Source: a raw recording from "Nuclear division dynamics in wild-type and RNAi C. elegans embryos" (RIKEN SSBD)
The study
A collection of 3D time-lapse DIC recordings of early C. elegans embryos, either wild type (N2) or with one gene silenced by RNAi, made to measure nuclear division dynamics.

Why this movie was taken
It is one recording of many, and was not chosen for what it shows. It films one embryo after RNAi of rps-3 (labelled Y71H2 in the record); wild-type embryos filmed in the same format are in the collection. Imaging is label-free DIC: there is no fluorescent marker, and the grey relief reflects optical differences in the specimen, not a particular molecule. The six panels are six focal planes of the same embryo, 3.5 µm apart, in reading order, so a nucleus can pass from one panel to the next; this is not a projection. Scale 0.158 µm per pixel. There are 180 frames, 40 s apart, from 0 to 119.3 min; time since fertilisation is not recorded, so 0 is only the start of recording. Anterior is not marked. Each frame was shrunk and divided by its median brightness, so overall brightness changes over time cannot be read. 18 frames are missing and appear black.

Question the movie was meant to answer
When, where and in what order do nuclei divide in an early embryo in which rps-3 is silenced, and does this differ from wild type?

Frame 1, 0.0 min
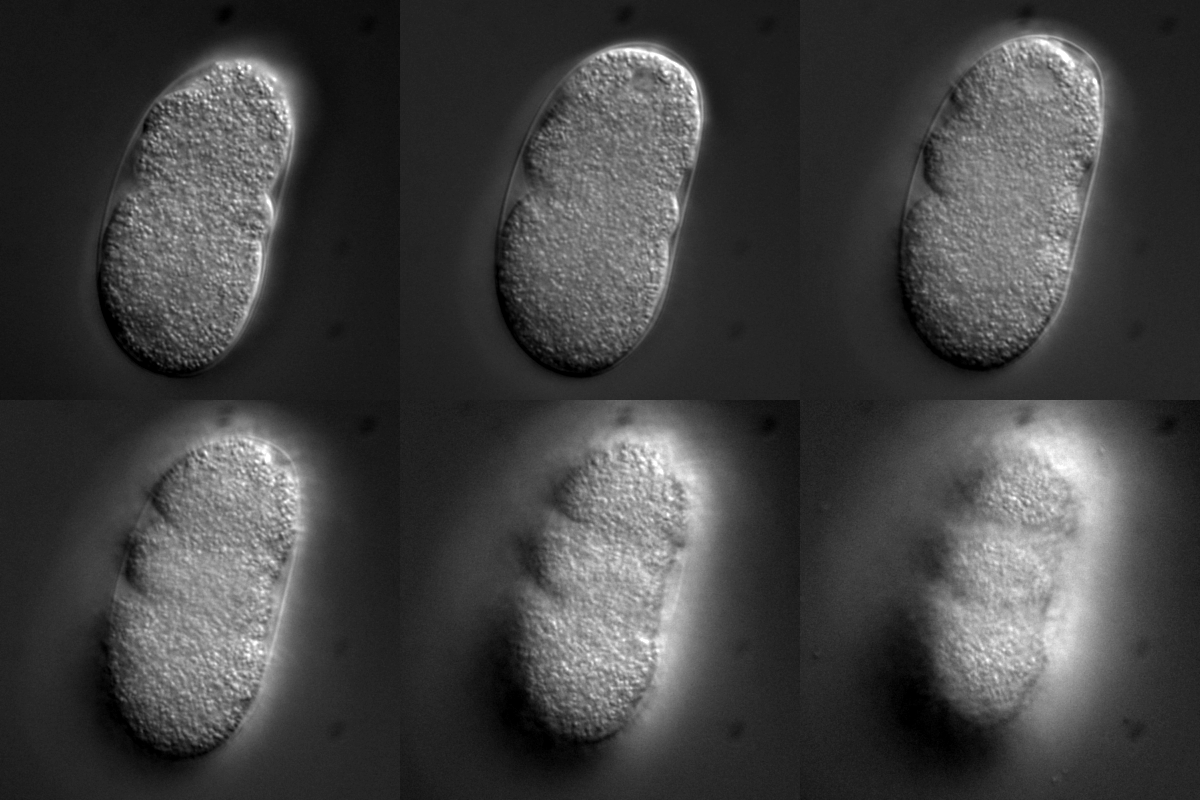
This is a one-cell *C. elegans* embryo inside its eggshell, its cytoplasm packed with yolk granules that give DIC its rough texture. Nuclei exclude these granules and so appear as smooth discs. In wild type, the sperm-derived centrosomes trigger polarisation: actomyosin flows toward the future anterior, the cortex ruffles and a transient pseudocleavage furrow forms. The maternal and paternal pronuclei then meet, and an off-centre spindle produces a larger anterior AB and a smaller posterior P1, with AB dividing before P1. RPS-3 is a protein of the small ribosomal subunit, so its depletion should limit protein synthesis. The recording tests whether this alters the timing, position or order of divisions, although maternal ribosomes and proteins may buffer the early cycles.

The zygote is probably in the polarising phase, before the pronuclei meet. Its cortex is contracting, with opposed indentations near mid-length and further folds in the deeper planes, yet the granular cytoplasm runs uninterrupted between them, which favours ruffling and pseudocleavage over completed cytokinesis. A small clearing near one pole, in the second and third planes, is probably a pronucleus; its parental origin is unclear. I see no convincing second pronucleus or spindle, and the anterior end cannot yet be assigned.

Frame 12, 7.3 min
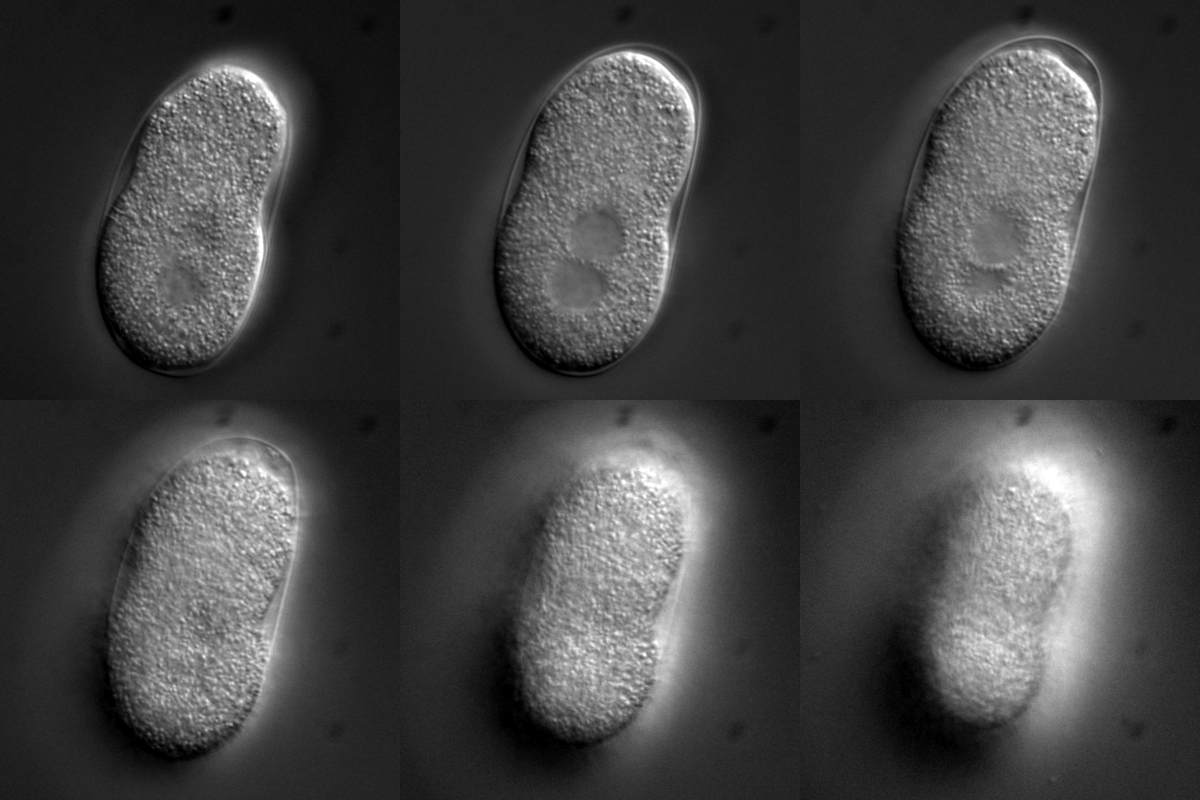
The zygote has polarised, and its pronuclei are meeting. A second pronucleus appeared against the pole opposite the first by 0.7 min; both enlarged, consistent with nuclear import and chromatin decondensation. A deep furrow formed by 2.7 min, persisted through 6.0 min, then relaxed to a shallow waist. Since the first pronucleus then passed through that waist, no membrane had sealed the halves: this was pseudocleavage, driven by cortical actomyosin, not cytokinesis.

The axis can now be inferred. The first pronucleus is probably maternal: it moved slowly, then covered roughly 15 µm between 6.0 and 7.3 min, consistent with dynein hauling it along microtubules from the sperm centrosomes. The other, probably paternal, advanced only about 6 µm from its pole in the same interval, marking that end as posterior. The pair now lies side by side in the posterior half, as in wild type, so polarisation and migration do not visibly fail after rps-3 RNAi; maternal stores probably suffice.

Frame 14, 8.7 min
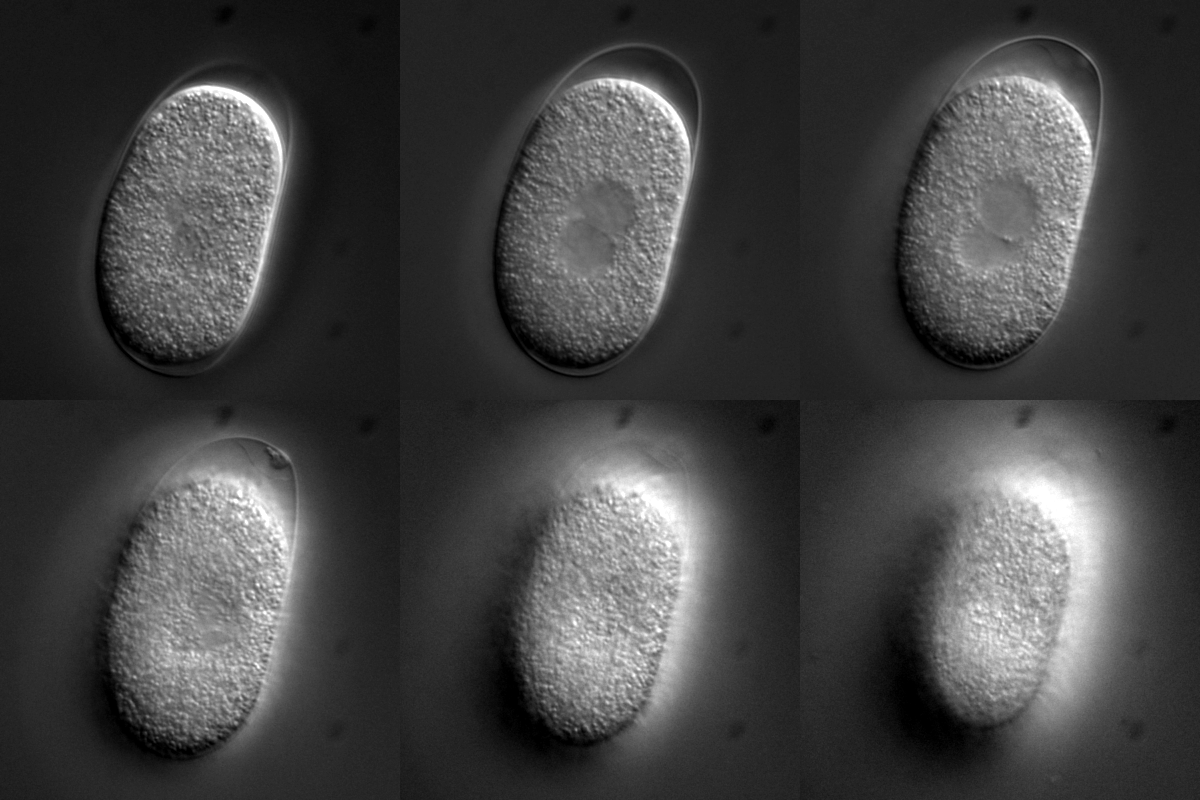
The joined pronuclei are centring while the zygote's cortex relaxes. By 8.0 min the pronuclei are pressed together, and by 8.7 min the pair has moved anteriorly by roughly 5 µm, from the posterior third to about mid-cell. In wild type, dynein pulls on microtubules from the two centrosomes at the pronuclear junction, centring the complex and rotating it onto the long axis. The same machinery probably acts here, but I see no clear rotation. Both clearings and the boundary between them persist, so the nuclear envelopes have probably not yet broken down.

The pseudocleavage waist vanishes by 8.0 min, and the anterior surface draws back from the eggshell. The zygote rounds into a shorter oval, as expected when a constricted cell refills its waist without changing volume. A small body against the shell in the exposed space is probably a polar body, which would support the anterior assignment. Nothing yet indicates a failed step after rps-3 RNAi.

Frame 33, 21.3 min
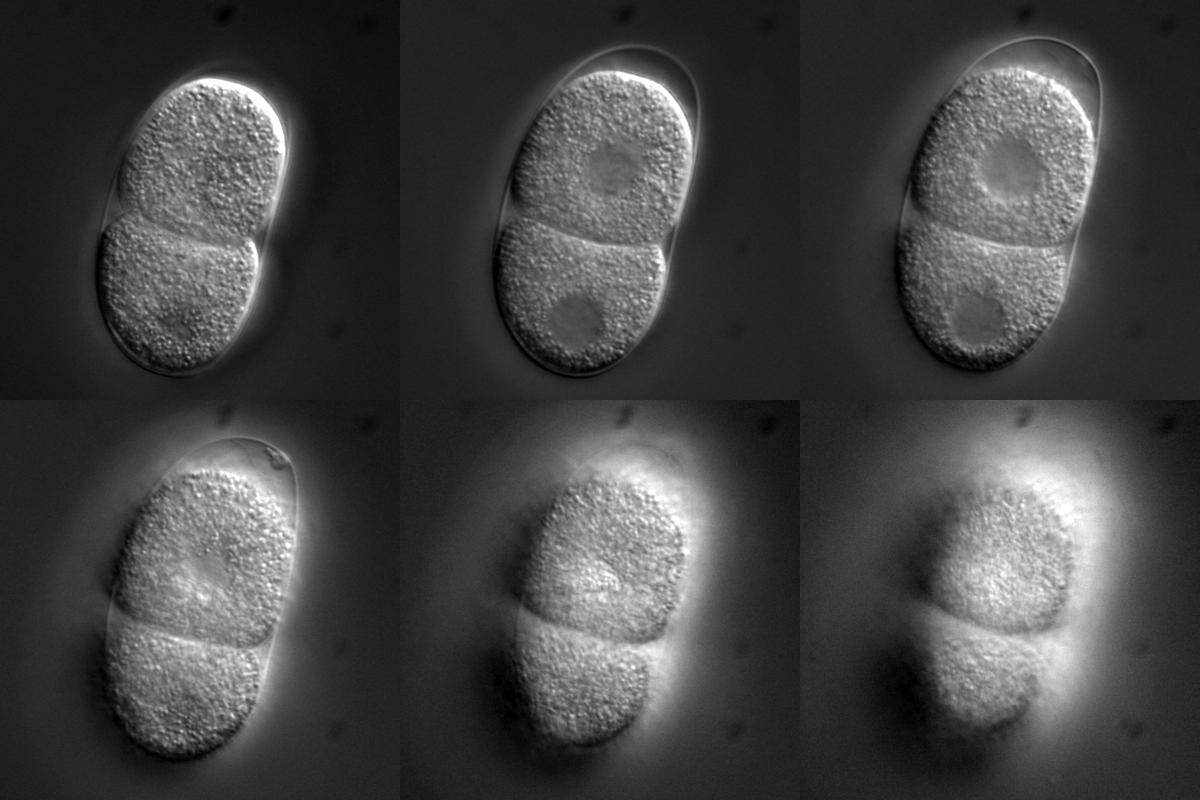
The zygote has completed its first mitosis and unequal cleavage, leaving a larger anterior AB and a smaller posterior P1 in interphase or early prophase. Both pronuclei are still outlined at 9.3 min and dissolve between 10.0 and 10.7 min, consistent with nuclear envelope breakdown. By 12.7 min a granule-poor clearing stretches along the long axis, so the spindle aligned even though rotation was not evident. The furrow is cutting in at 14.0 min, about 3.5 min after envelope breakdown, and a boundary separates the cells in most planes by 15.3–16.0 min. In wild type, stronger posterior cortical pulling by GPR-1/2, LIN-5 and dynein displaces the spindle, and actomyosin cuts near its midzone; the inequality here suggests the same machinery worked.

A nucleus is visible in P1 by 16.0 min and in AB by 16.7–17.3 min; both then become larger and sharper, consistent with envelope reassembly, import and chromatin decondensation. P1's nucleus also shifts toward the posterior pole, perhaps through centrosome-based pulling. Both nuclei remain intact, so the AB-before-P1 order is untested. This first cycle still gives no clear sign of an rps-3 defect.

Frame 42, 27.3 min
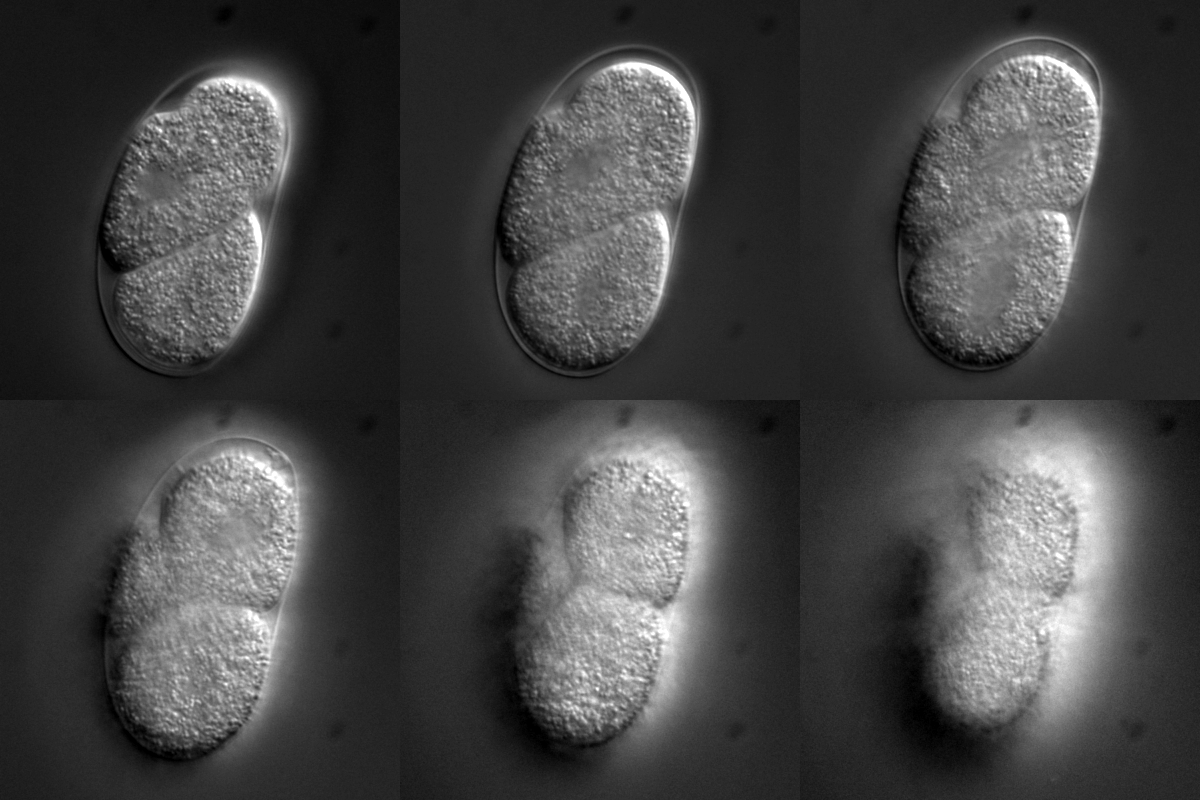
AB enters mitosis ahead of P1 and is already cleaving, so the order of division follows wild type despite rps-3 RNAi. AB's nuclear disc fades around 25.3 min. By 26.7 min granule-poor areas lie on opposite sides of the cell at different depths, consistent with separating spindle poles in a transverse, tilted spindle. P1's nucleus is still sharp at 26.0 min, blurs and elongates along the long axis at 26.7 min, and has lost its disc by 27.3 min, so its envelope broke down one to two minutes after AB's and a spindle is probably already forming. In wild type P1 divides roughly 2 min after AB, reflecting unequal PLK-1 and cyclin B3 and stronger replication-checkpoint delay in P1 [PMC7859328].

Before this, P1's nucleus moves back from the posterior pole toward mid-cell by 24.0 min, consistent with dynein-driven centring; rotation cannot be seen.

Between 26.7 and 27.3 min, AB elongates and skews against the confining eggshell, tilting its border with P1 and filling the anterior gap. A furrow indents AB's anterior side, but granular cytoplasm still bridges the halves, so cytokinesis is incomplete.

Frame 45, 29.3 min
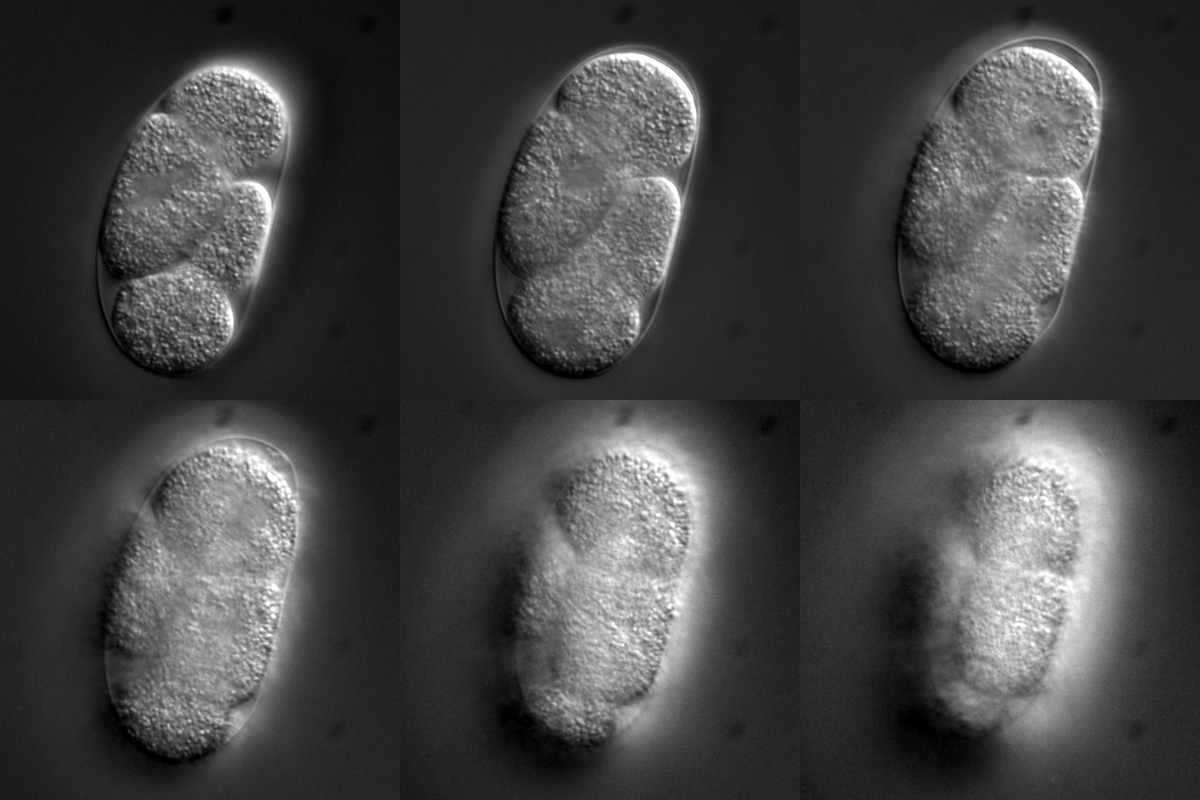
The embryo is moving from two cells to four: AB separates into ABa and ABp, then P1 cleaves into EMS and P2. A boundary crosses AB in most planes by 28.7 min. P1's clearing lengthens along the long axis, and a furrow then cuts deeply between 28.7 and 29.3 min, about 2 min after AB's and about 3 min after its own envelope broke down, close to wild type. Granules still bridge P1's halves in the middle planes, so its cytokinesis may be unfinished.

The longitudinal cleavage implies that P1's spindle aligned. As P1 elongates, future EMS pushes several micrometres anteriorly beneath ABp, probably because the eggshell confines it, giving the wild-type rhomboid. ABp marks dorsal and EMS ventral. ABp also abuts P2, the contact used for APX-1/GLP-1 signalling in wild type. A clearing in ABp is probably a re-forming nucleus. Division order and geometry remain normal after rps-3 RNAi.

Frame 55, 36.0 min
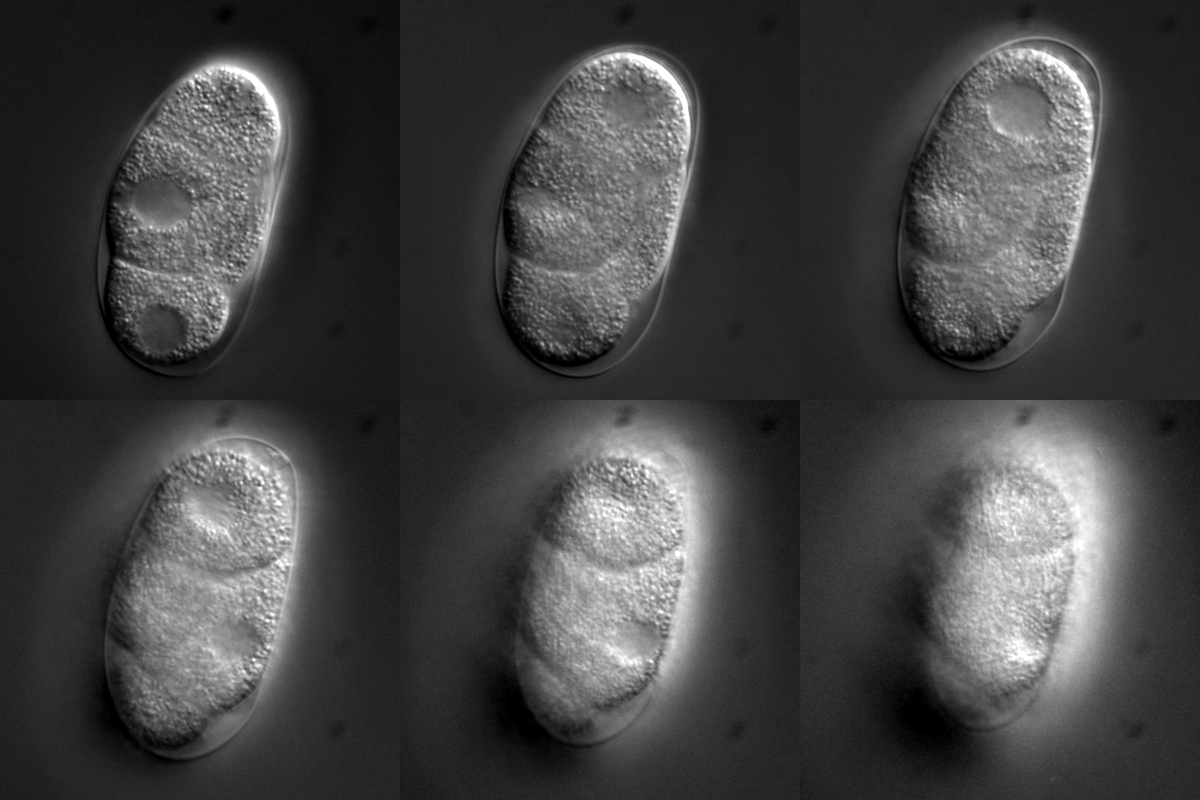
The embryo has completed its four-cell stage and is in interphase or early prophase, with four nuclei rebuilt. A complete boundary isolates P2 by 30.7 min, so P1's cytokinesis has finished. The re-forming nucleus suspected in ABp is confirmed: ABa and ABp show sharp, growing discs by 31.3 min, P2's is distinct by 32.7 min, and EMS's appears in the deeper planes by 34.0 min. The AB nuclei probably lead because AB divided first, and reach roughly 8 µm across; P2's is smaller. ABp's nucleus shifts a few micrometres toward the shell, perhaps through centrosome-based pulling.

The cells lose their mitotic roundness and flatten together, closing the clefts, probably through falling cortical tension and adhesion. ABp's nucleus now lies in the nearest plane and EMS's about 10–14 µm deeper, so the dorsoventral axis is tilted toward the viewer. In wild type, P2 signals to ABp and EMS at this stage, which DIC cannot show. About 8 min after AB cleaved, intact nuclei give no evidence of delay after rps-3 RNAi.

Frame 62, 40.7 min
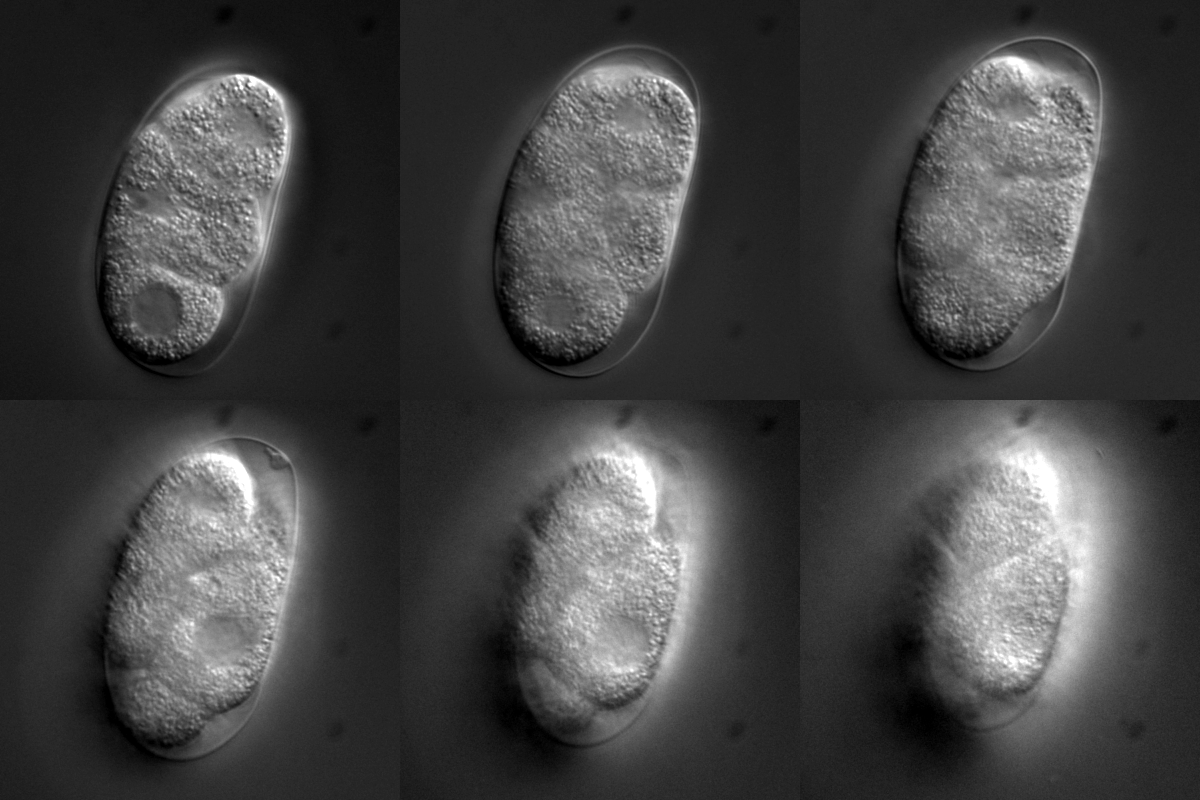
ABa and ABp divide nearly together while EMS and P2 stay in interphase or prophase. Both AB nuclear discs dissolve between 37.3 and 38.7 min, consistent with envelope breakdown. By 40.0 min the AB cells are reshaping, and by 40.7 min clefts cut their surfaces and paired clearings suggest separated poles or early daughter nuclei. Cytokinesis looks under way, but I cannot show it is complete.

ABa's near clearing lies across the cell from its deeper one, which, given the tilt of the embryo, fits the left–right division of wild type. As ABa divides, it withdraws from the anterior shell, probably because cortical tension rises.

EMS's nucleus enlarges and moves inward from the ventral surface, perhaps centred by dynein, and P2's grows modestly; both remain intact. The wild-type order therefore holds, reflecting cell-cycle asynchrony inherited from P1. AB cells cleave again after roughly 12–13 min, so rps-3 RNAi shows no obvious slowing; whether EMS or P2 lags abnormally is still open.

